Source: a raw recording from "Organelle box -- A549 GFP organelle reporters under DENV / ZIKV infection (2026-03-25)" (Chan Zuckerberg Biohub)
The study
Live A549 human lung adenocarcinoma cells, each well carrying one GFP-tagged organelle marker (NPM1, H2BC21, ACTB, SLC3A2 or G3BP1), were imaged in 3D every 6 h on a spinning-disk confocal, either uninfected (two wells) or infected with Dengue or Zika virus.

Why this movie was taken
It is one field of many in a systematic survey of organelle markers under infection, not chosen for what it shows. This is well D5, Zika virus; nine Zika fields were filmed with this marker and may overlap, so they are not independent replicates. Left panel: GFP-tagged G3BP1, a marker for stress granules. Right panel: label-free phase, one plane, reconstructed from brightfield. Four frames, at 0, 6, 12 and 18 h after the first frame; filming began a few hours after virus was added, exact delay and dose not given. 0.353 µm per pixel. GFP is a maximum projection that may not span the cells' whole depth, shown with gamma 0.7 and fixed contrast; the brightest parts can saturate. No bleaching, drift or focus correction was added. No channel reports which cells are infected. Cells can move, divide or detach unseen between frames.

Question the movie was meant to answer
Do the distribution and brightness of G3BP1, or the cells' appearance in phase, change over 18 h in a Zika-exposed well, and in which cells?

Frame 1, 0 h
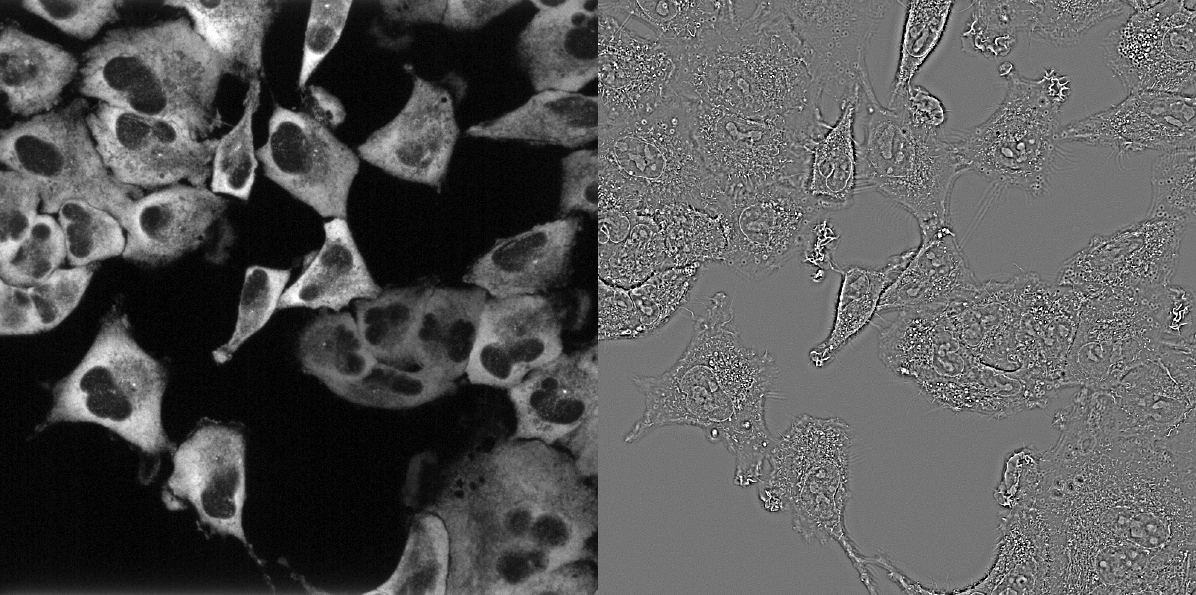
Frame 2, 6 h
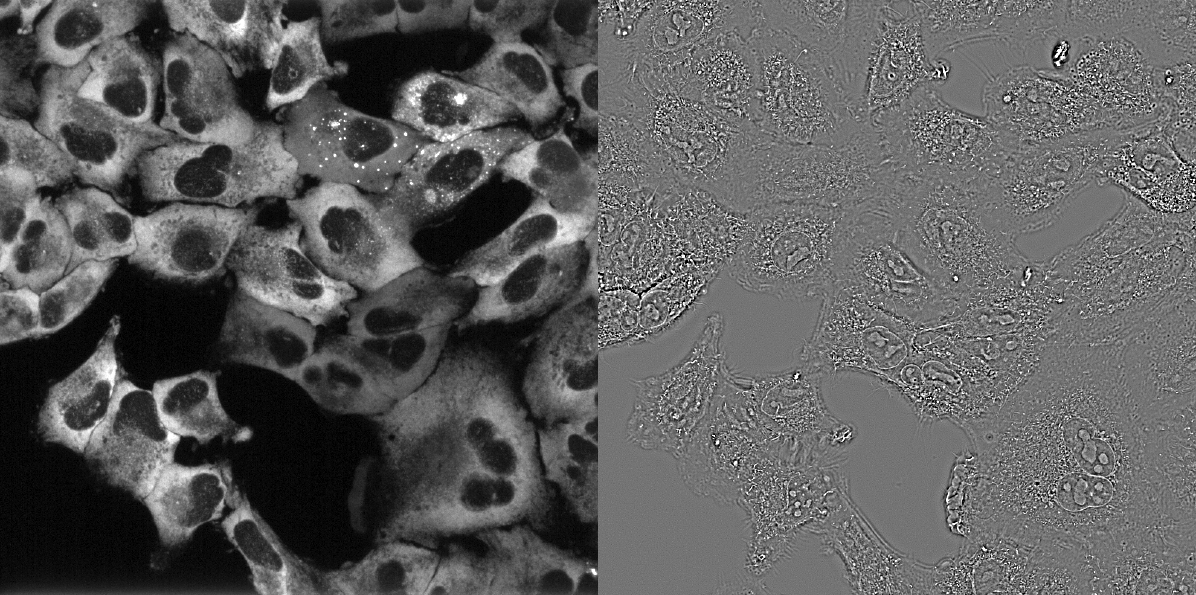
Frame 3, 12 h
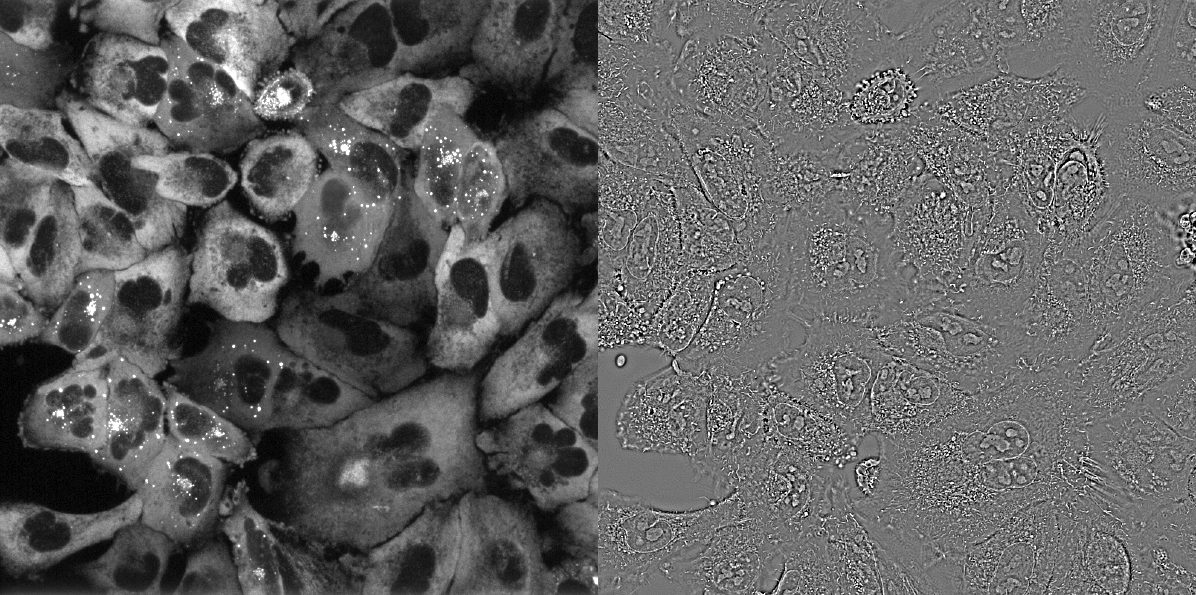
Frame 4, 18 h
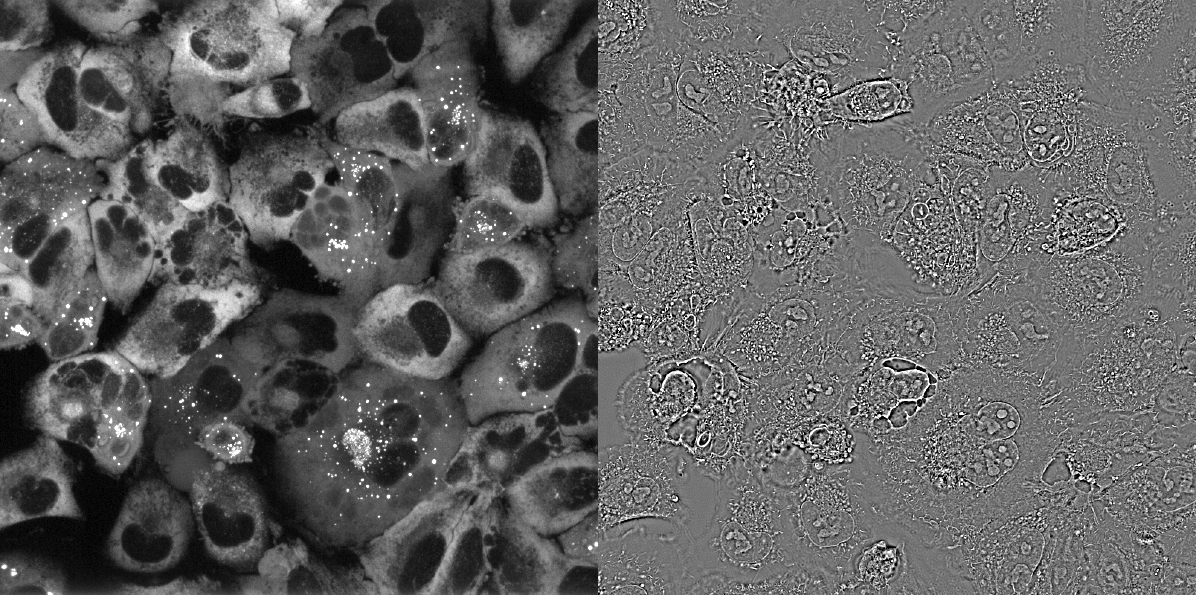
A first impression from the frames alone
A diffuse juxtanuclear G3BP1 patch becomes a compact field of tiny granules at the same site. Seen: at 12 h this cell has one soft-edged G3BP1-rich patch beside its nuclei and few or no clear granules. At 18 h the same site holds a tightly packed mass of fine puncta, with separate rounder granules scattered through the rest of the cytoplasm. Known: stress granules commonly appear as many dispersed foci that later fuse and may move along microtubules toward the cell centre. Inference: here G3BP1 concentrates regionally before it resolves into granules, so the patch may be a nucleating territory such as remodelled ER, a viral RNA-rich zone or the centrosome/Golgi area. The patch could also be granules too small or too mobile to resolve. The cell's large size and distinctive nuclei make its identity more secure than most.

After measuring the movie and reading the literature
Smooth stress-protein patch precedes granules beside the nucleus
In two cells followed in a Zika-exposed well, a stress-granule protein gathered in one smooth-looking patch beside the nuclei, and six hours later that area was packed with granules and others were scattered through the cell; two other cells with such a patch formed no granules in that time, and whether a patch turns into granules cannot be seen.

Four granule-free patches of G3BP1 beside the nucleus could be followed from 12 to 18 h in Zika fields of one well. Two were followed by a packed granule cluster and two were not. Conversion of patch into granules could not be tested: there are no frames in between, no z-planes and no viral, ER or centrosome marker.

The reported cell is one of the two. At 12 h this large flat cell with paired nuclei carries a patch of 63 µm², about three times local cytoplasm, with relative texture like plain cytoplasm while neighbours' granules are sharp. At 18 h the same cell, recognised by its nucleoli, has a packed granule field on the same side of the nuclei and about 78 granules around it. Whole-cell GFP is constant, so protein was redistributed; the excess at the patch at least doubled. No patch is visible at 0 or 6 h. The second cell is in ZIKV_0. The two counter-cases are in ZIKV_2 and ZIKV_3. One uninfected field shows neither structure by eye.

'Diffuse' is limited. Blurring the 18 h cluster by half a micron gives the 12 h texture, four peaks are already present, and absolute texture exceeds cytoplasm. Tiny granules may already be there. Maximum projection is unlikely to create a threefold patch, but with limited depth it could smooth granules out of focus.

What is the patch? In this cell and the ZIKV_2 cell it fills a granule-poor core in phase; in the ZIKV_0 cell it does not. Zika gathers ER into one compartment beside the nucleus around the centrosome between 12 and 24 h, in A549 too. I infer G3BP1 is concentrated in that zone. Print disagrees: it lies with dsRNA in Huh7 but is not enriched in replication organelles of RNase L-knockout A549. Late granules fit eIF2alpha phosphorylation after 12 h.

Against a required patch stage, some cells are granular with no earlier patch seen, one cell may show granules, then haze, then granules, and many granular cells simply have a juxtanuclear cluster plus scattered granules, as if granules gather at the centrosome.

So the first reader's observation stands; 'nucleating territory' is one possibility. The nearest paper is PMC6613768; what remains new is the live order in two cells, not found in a limited open-access search. Minute-scale single-plane imaging with a replication-site marker would decide it.

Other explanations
Probabilities overlap, since some rivals can be true together.
(a) Granules below resolution already at 12 h that then coarsen: about 35%. For: 0.5 µm blur reproduces the texture, absolute texture is above cytoplasm, 4 peaks are present. Against: relative texture equals ordinary cytoplasm and granules in neighbours are resolved.
(b) Granules form throughout and gather at the centrosome independently of the patch: about 30% as the origin of the 18 h cluster. For: many granular cells show a juxtanuclear cluster plus scattered granules, and some, as in ZIKV_3 near (100,283), are granular at 12 h with no patch at 6 h. The 6 h gap cannot exclude it.
(c) Aggresome or Golgi/centrosome accumulation of GFP-G3BP1 not specific to viral RNA: about 25%. Zika replication sites in A549 take on aggresome features, so this overlaps with the main explanation.
(d) Projection, thickness, defocus or display: under 7% for the patch itself. A maximum projection adds thickness only weakly, enrichment is about 3x, contrast is fixed, and neighbours are sharp. Local defocus or granules outside the projected range could still make granules look smooth, which feeds (a).
(e) Wrong cell: under 2% here (nuclei match); higher for ZIKV_0, matched by shape and position only.

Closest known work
Nearest, opened: PMC6613768: Zika in Huh7, fixed at one day; G3BP1 diffuse in mock, strongly colocalised with dsRNA in infected cells, present in isolated replication complexes. Same: G3BP1 gathered at replication sites. Left as new: only the order in living cells, smooth patch before visible granules, in 2 cells.
PMC10830107 (opened): A549 RNase L-KO, Zika 24 h, fixed; 10% of infected cells have canonical granules, viral RNA depleted from them, G3BP1 not enriched in replication organelles. Conflicts with the patch being a replication site, unless it is an earlier stage or the cell lines differ.
PMC8699624 (opened): juxtanuclear centrosome-centred Zika compartment with bean-shaped nucleus; the passages returned had no G3BP1.
PMC13288479 (opened): asymmetric Zika/West Nile replication sites at the MTOC in A549 with aggresome features; G3BP1 granules in about 30% of West Nile-infected cells at 24 h; fixed.
PMC13517270 (opened): NS3 alone builds a similar compartment; no G3BP1 hit.
PMC10653888 (opened): p-eIF2alpha after 12 h, peak 24 h, in A549 via PKR; fits late granules.
PMC5225315 (opened): flaviviruses suppress granule formation.
PMC13387004 (abstract only): G3BP1 at lipid droplets in hepatitis C infection can still form granules.
PMC12282152 (abstract only): SHFV draws G3BP1 to replication sites without bona fide granules.

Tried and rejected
Two automatic patch detectors fired on cell edges, debris and whole bright cells, in the uninfected field too, so their counts are not used and the absence in uninfected cells rests on inspection, not on a validated detector. A 6 x noise peak count was replaced by a fixed threshold. Gross defocus and thickness are disfavoured. The uninfected2 movies were not opened (GFP listed as missing in one; five-movie limit). The Dengue cases, called looser repeats in my first draft, are no longer counted as repeats.

